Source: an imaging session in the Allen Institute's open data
# When a mouse starts to run, inhibitory cells in visual cortex join in two waves

A well-known account of how running changes vision puts one cell type first. Running excites VIP interneurons, these silence somatostatin interneurons, and the excitatory cells are set free. In the primary visual cortex of this mouse, the cells that look most like VIP cells came last. While pictures were flashing, deep, image-driven inhibitory cells surged within a fraction of a second of the first stride. The superficial, VIP-like cells needed about two and a half seconds to get halfway up, and as they rose the image-driven cells fell back.

The same superficial cells held a second surprise. When an hour of flashing pictures ended, they rose above their running level, and the population's average matched that of a run, although the mouse was sitting almost still before a blank screen.

## The circuit and the experiment

Cortical inhibition is divided among a few families. Parvalbumin (PV) cells inhibit the cell bodies of excitatory neurons, and somatostatin (SST) cells inhibit their dendrites. Vasoactive intestinal peptide (VIP) cells mainly inhibit SST cells, which inhibit them in return. Layer 1, just under the surface, has further types, including neurogliaform cells. Which family is most active decides where on an excitatory neuron inhibition lands.

This five-month-old male mouse made the calcium indicator jGCaMP8s in inhibitory neurons of all families. The Allen Institute imaged eight planes together, each 400 µm wide, from 32 to 318 µm deep, about 11 times a second. They held 438 usable cells. Activity is given as ΔF/F, the percentage by which a cell's fluorescence exceeds its baseline, after correction for stray light from surrounding fibres. Differences are given in percentage points. The cells carry no label of family, so every family name attached to them below is a guess from depth and behaviour.

The head-fixed mouse was free to run on a disc. For an hour, natural images flashed for 250 ms every 750 ms. One image repeated until it was replaced by another, and a prompt lick at the change earned water. There were 335 changes, and 179 flashes were left out without warning. By the design of this training stage, the eight images were a second set, introduced late but no longer brand new. Five minutes of grey screen came before and after the task, and a short film repeated at the end.

The mouse ran for half of the hour, typically at 39 cm/s, and sat for the other half. Few licks were recorded. The session therefore says much about state and little about reward. No pupil or eye measurements were available, so arousal can only be inferred.

## Four groups share one strong running signal

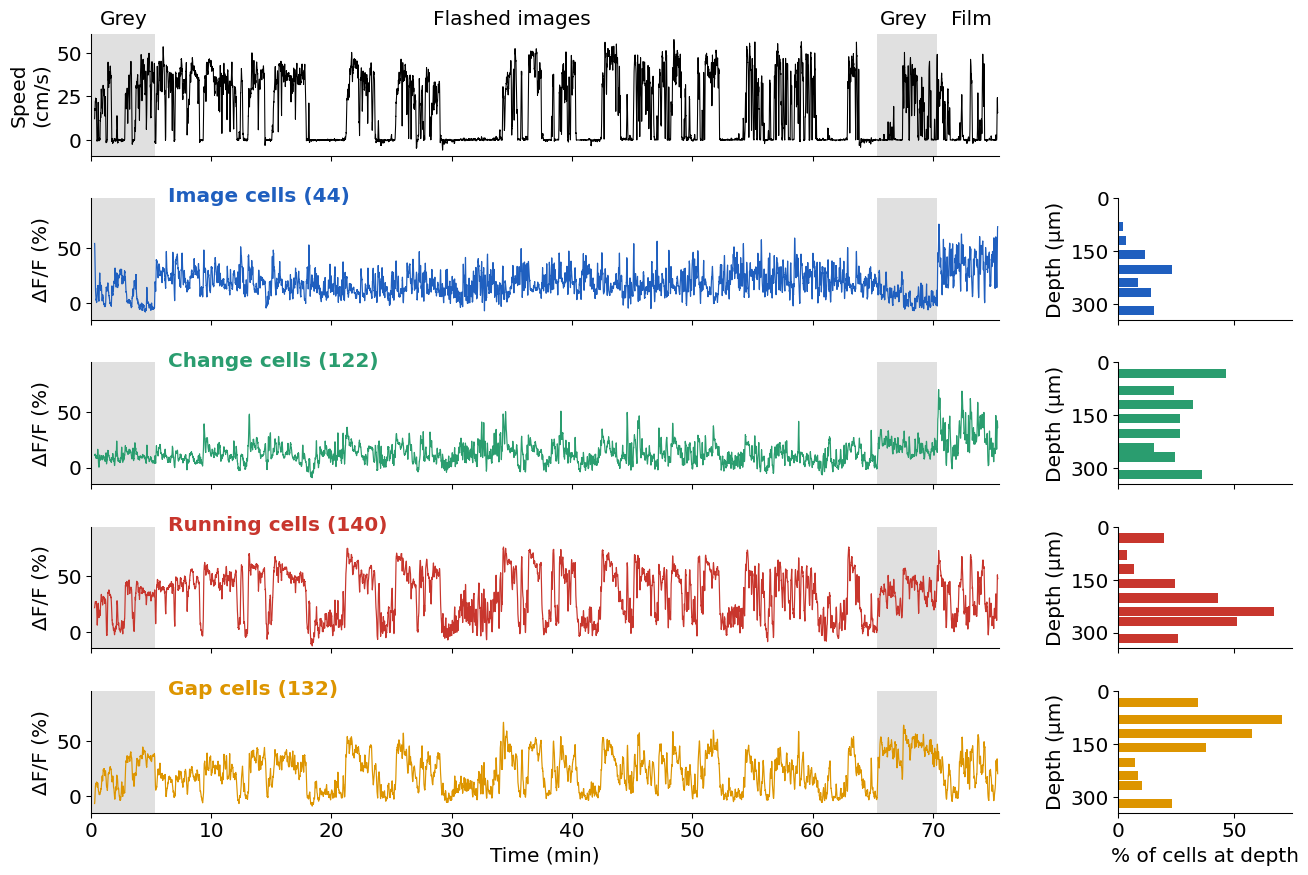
The traces show the mean activity of four groups of cells through the session, and the bars show each group's share of the cells at each depth.

Running dominated the population. During the task, 373 cells (85%) were reliably more active when the mouse ran and only 32 (7%) were less active. Mean activity rose from 8% to 33%. A single shared pattern carried 41% of the second-to-second variance and followed speed with a correlation of 0.75. Movement of the brain is an unlikely cause, since it should dim about as many cells as it brightens.

Beneath this common signal, and with slow trends set aside, the cells fell into four groups that fluctuated together. They are named here for what they did best.

The 44 **image cells** answered the flashes strongly. Most (35) lay at 200 µm or deeper, and none in the top plane. They resemble SST cells.

The 132 **gap cells** climbed during the grey gaps between images and were knocked down by each flash. Four-fifths lay at 160 µm or shallower, and they made up 70% of the cells at 80 µm. They resemble VIP cells.

The 140 **running cells** went from 10% at rest to 55% during running, about ten times their response to a flash. Four-fifths lay at 200 µm or deeper. They had the largest cell bodies, with a median cross-section of 170 µm² against 111 µm² for gap cells, partly because deep cells were larger. Many may be PV cells, which running can excite (Pakan et al., 2016), although on a grey screen PV cells at these depths are more often suppressed (Dipoppa et al., 2018).

The 122 **change cells** responded best to a newly changed image. They occurred at all depths and made up 46% of the top plane, in layer 1. They are probably a mixture of families.

The two halves of the hour, taken separately, put 79% of cells in the same group, where chance would give 28%. Image cells were the most distinct, while the other three groups shaded into one another. That fits other work in which the state dependence of molecularly identified interneurons varies along a continuum (Bugeon et al., 2022).

## The VIP-like cells are the last to join a run

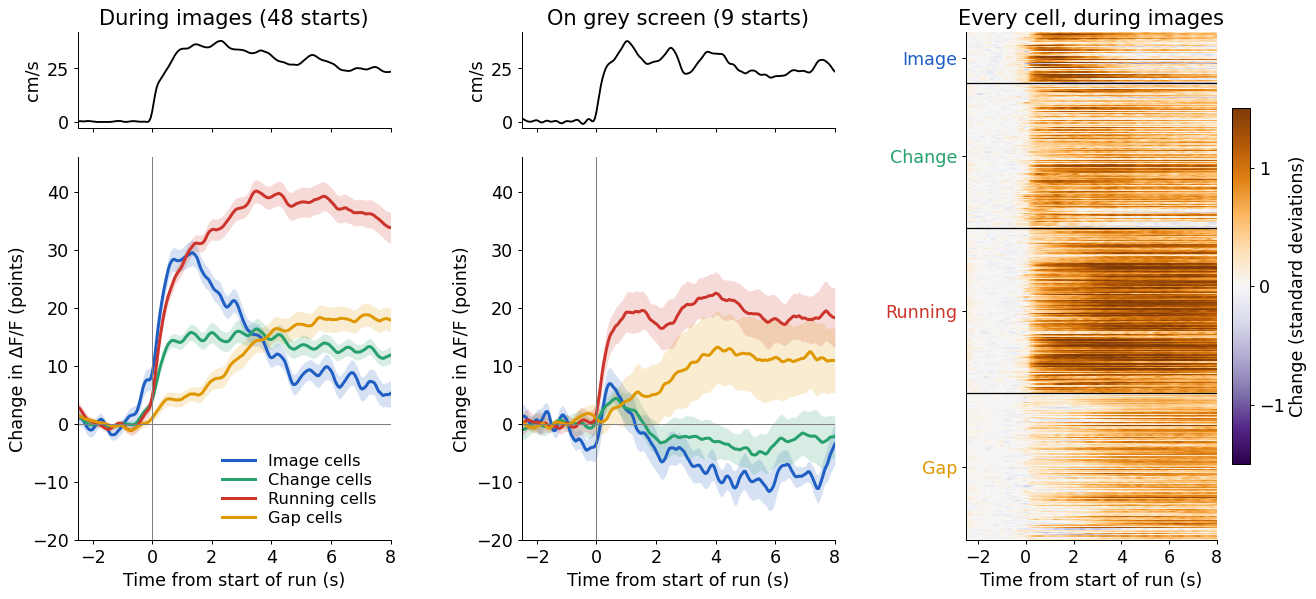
The curves follow each group as the mouse starts to run, with shading for the standard error across starts. The right panel shows every cell.

The mouse made 48 clean starts from rest during the task. Image cells and change cells reached half of their rise about 0.2 s after the disc passed 5 cm/s, keeping pace with speed itself. Running cells followed at 0.45 s. Gap cells took about 2.5 s (95% interval, 2.0 to 3.1 s).

The first wave did not last in the image cells. They stood 28 points above rest after one second but only 8 points above it after five to seven seconds, and they fell back in 45 of the 48 starts. Over the same interval, gap cells went from about 5 points to about 18. Running cells stayed high throughout. Speed changed little, from 33 to 28 cm/s, and the handover also appeared in runs with no pause.

Gap cells were not simply sluggish. They made a small, prompt step at the first stride, paused, and then climbed again, fastest in the third second. A slow indicator alone would not produce that second climb. The same cells could also gain 13 points within three-quarters of a second when an image was omitted.

Stray light rose at once and partly masked the delay in dim cells. In the brightest third of the gap cells, the half-rise was 2.5 s even with no correction for that light. The delay also did not depend on where the group borders were drawn: across the population, the more a cell rose during omissions, the later it joined a run (rank correlation 0.45).

If the family guesses are right, VIP cells do not silence SST cells in the first second of a run, because the SST-like cells are then at their peak. A plausible alternative has two steps. Fast excitation from local excitatory cells, thalamus or motor-related input first drives most interneurons. A slower signal, perhaps acetylcholine or noradrenaline, then brings in the VIP cells, which cut SST activity back. Dendrites would be strongly inhibited as movement begins and relieved only if it continues. Neither excitatory cells nor neuromodulators were measured here.

## Image cells and gap cells fluctuate in opposition

The image cells' surge seemed to need something to look at. In nine starts on the grey screen, they rose only briefly and then sank about 9 points below their resting level, while running cells still rose. Over the opening grey period, the typical image cell went from 10% at rest to 1% during running, a fall that the group showed only after correction for stray light. With images on the screen it went from 9% to 18%, although sustained running still lowered about a quarter of the image cells.

Something like the textbook suppression thus appeared on a blank screen, and visual drive may have masked it. Identified SST cells also change their response to running with visual context (Pakan et al., 2016). The match is imperfect, because other work found SST cells suppressed mainly in darkness and mostly excited on grey (Dipoppa et al., 2018). The image cells may be only one subtype.

The opposition also showed from moment to moment. During steady running, with image and speed accounted for, flashes on which image cells were unusually active were flashes on which gap cells were unusually quiet. The two group averages correlated at −0.35, against a chance range of ±0.09. Without correction for stray light, which all cells share, the correlation stayed clearly negative only among bright cells.

At rest the two groups looked nearly unrelated (0.08), because the population moved more nearly as one. The average pair of cells correlated at 0.22 during rest and 0.08 during running. Part of the resting figure went with fidgets, since it fell to 0.13 when the disc was entirely motionless. This shared fluctuation barely weakened over 250 µm, and it hid the opposition without abolishing it. For a given level of activity in the running cells, image cells and gap cells correlated at about −0.45 both at rest and during running, with or without correction for stray light.

Mutual inhibition between SST and VIP cells would produce such a seesaw, as would an input that pushes them in opposite directions. Whether the image cells' surge holds the gap cells back is unsettled. Starts with a larger surge had a smaller early rise in gap cells (rank correlation −0.41), but only after correction for stray light. On grey there was little surge, yet gap cells still took about 2.3 s, which hints at another cause. They rose in only five of nine starts, however, leaving that figure uncertain (about 1 to 4 s).

## During running, a missing image lets a ramp continue

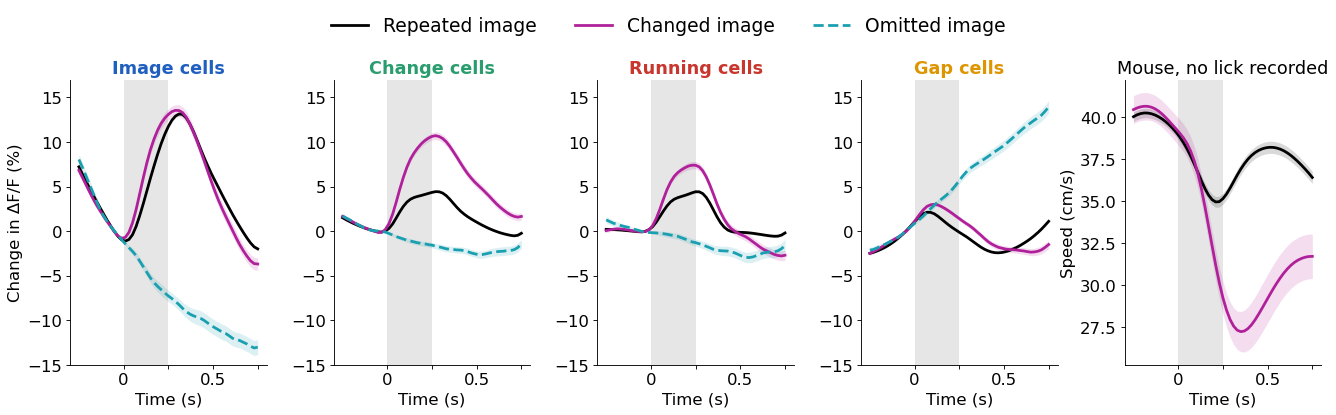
These curves come from flashes during running, and the last panel shows the mouse's speed. The grey band marks when the image was shown or was due.

When a flash was omitted, 169 cells (39%) rose above their usual course and 139 (32%) fell below it. The risers included 112 of the 132 gap cells. They made up 62% of cells in the top three planes and 26% of those at 200 µm and below.

In the running mouse, gap cells showed little sign of surprise at the moment the image failed to come. They were already climbing at 12 points per second before it was due, and carried on at 14 to 17 points per second afterwards. On ordinary cycles, the image cut this climb short about 70 ms after it appeared, just as the other groups were responding.

Identified VIP cells ramp in this way with familiar images but are driven by novel ones (Garrett et al., 2020). By that measure, the circuit already treated this second image set as familiar. Electrical recordings in the same task also show ramps passing unbroken through omissions (Nitzan and Buzsáki, 2025). The simplest mechanism is recovery from inhibition left by the last flash, which needs no prediction of the next.

In the sitting mouse, gap cells were almost flat before the image was due, climbing only 1 point per second. They took off about a quarter of a second into the omission and gained about half as much as during running. That could be a slower recovery or a true response to the missing image.

## When the images end, a sitting mouse's interneurons average running levels

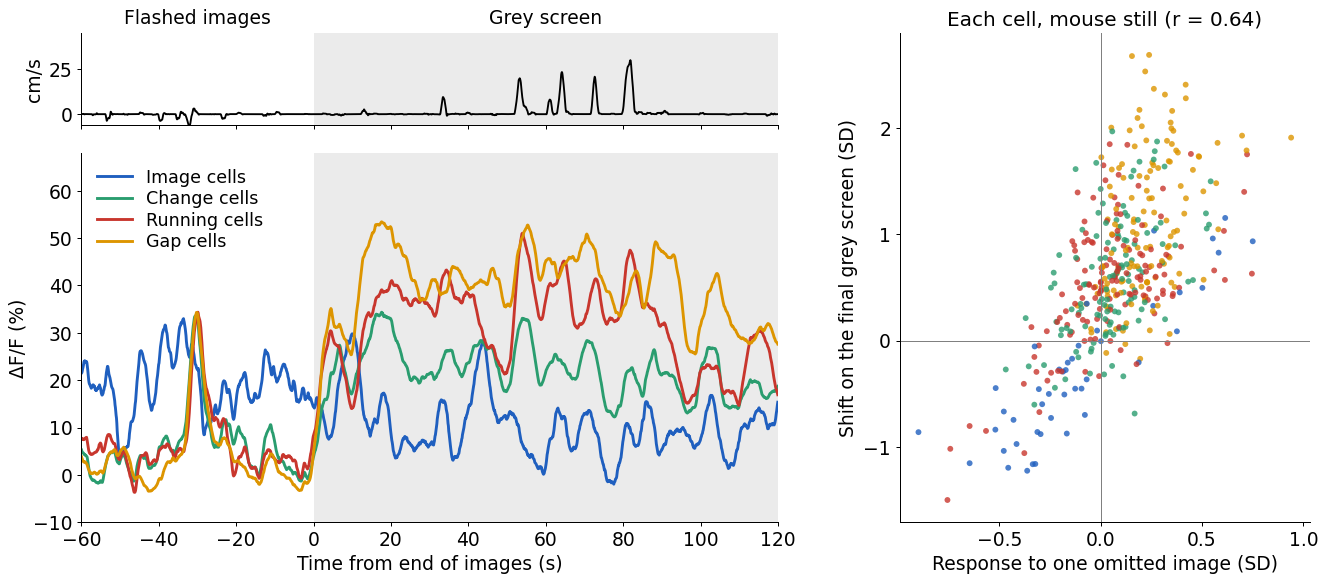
The left panel shows the end of the task. The right panel compares each cell's response to a single omission with its shift on the final grey screen, both in units of that cell's standard deviation.

The end of the task was in effect an omission that lasted five minutes, and it happened to find the mouse at rest. Mean activity went from 7% in the last minute of images to 32% between 10 and 50 s afterwards, while the disc averaged under 1 cm/s. That matches the 33% seen during running. No equally still 40 s of the task had exceeded 23%.

In all, 370 of the 438 cells rose, but the mixture differed from a run, and only half of the cells reached their own running level. Gap cells went from 4% to 43%, well above their 31% during running, and still averaged 38% in the resting moments of the last three minutes. Running cells rose from 6% to 34%, well short of their 55%. Only image cells fell as a group. The step took seconds, far too fast for the slow drift in focus.

A cell's response to one missing flash predicted its shift over these minutes, with a correlation of 0.64. It also predicted how the cell differed between the opening grey screen and the start of the task, when the mouse was running (0.68). Much of what looks like an omission signal is therefore probably a standing preference for a blank screen over pictures.

That preference does not explain the size of the rise. During 49 s of rest on the opening grey screen, an hour earlier, gap cells averaged only 4%. The end of a long routine may have aroused the mouse, or an hour of flashes may have left the circuit in a state that rebounded. The rise of the running cells favours arousal, and suggests that they report an alert state as well as movement of the legs. This was a single event, with no pupil record to settle the matter.

## A changed image draws larger or earlier responses

During running, a changed image drew a larger response than the same image repeated in 191 cells (44%), and a smaller one in only 9. Change cells gave 9.1 points to a change and 3.7 to a repeat. At rest they gave 6.1 and 1.5. The enhancement was gone by the next flash. Adaptation of their excitatory inputs to the repeated picture would be enough to explain it.

Image cells reached nearly the same peak either way during running, but their timing shifted. They took 160 ms to reach half of their response to a repeat, well behind change cells and running cells at 70 to 80 ms. A change brought this forward by about 40 ms, and seven of the eight images showed an advance. Without correction for stray light, lag and advance roughly halved. At rest, image cells took about 105 ms either way, and a change raised their peak instead, from 11 points to 16. Excitatory synapses onto SST cells are known to strengthen during a burst, which could account for a late response that advances with stronger input, though not for its dependence on running.

Image cells also carried the most detail about the picture. From their rise on a single flash, the 44 of them identified which of the eight images was shown on 37% of held-out trials. Equal numbers from the other groups managed 19% to 27%, and chance is 12.5%. Image cells followed the film most faithfully too, with a median correlation between repeats of 0.34 against 0.09 to 0.18. The division of labour was incomplete, however: image cells distinguished changes from repeats as well as an equal number of change cells did.

## Changes reached the legs even when no lick was recorded

On paper the mouse hardly performed, earning water on 25 of 330 scored changes and receiving five free rewards. That score is doubtful. Half of the 30 rewards were followed by no further recorded lick within four seconds. Perhaps the mouse had little thirst, the water did not reach it, or the sensor missed licks.

Its running shows that changes registered. On 148 changes during running with no recorded lick, the mouse slowed from 40 cm/s by an average of 11 cm/s, against 2 cm/s for repeats. The extra braking began about 150 ms after the image appeared, roughly 80 ms after change cells reached half of their response. It persisted after the last reward of the day.

Braking cannot account for most of the cortical response. Change cells gave 8.0 points when the mouse barely slowed and 9.3 when it braked hard, a modest difference that faded once image, starting speed and time in the session were allowed for. They gave only 2.6 when it braked during a repeat.

The braking could be a trained preparation to lick, or a reflex to a sudden visual difference. It varied from 2 to 22 cm/s depending on which image appeared, which fits a reflex at least as well. In either case, many trials scored as misses were changes that had altered both the activity of the cortex and the animal's stride.

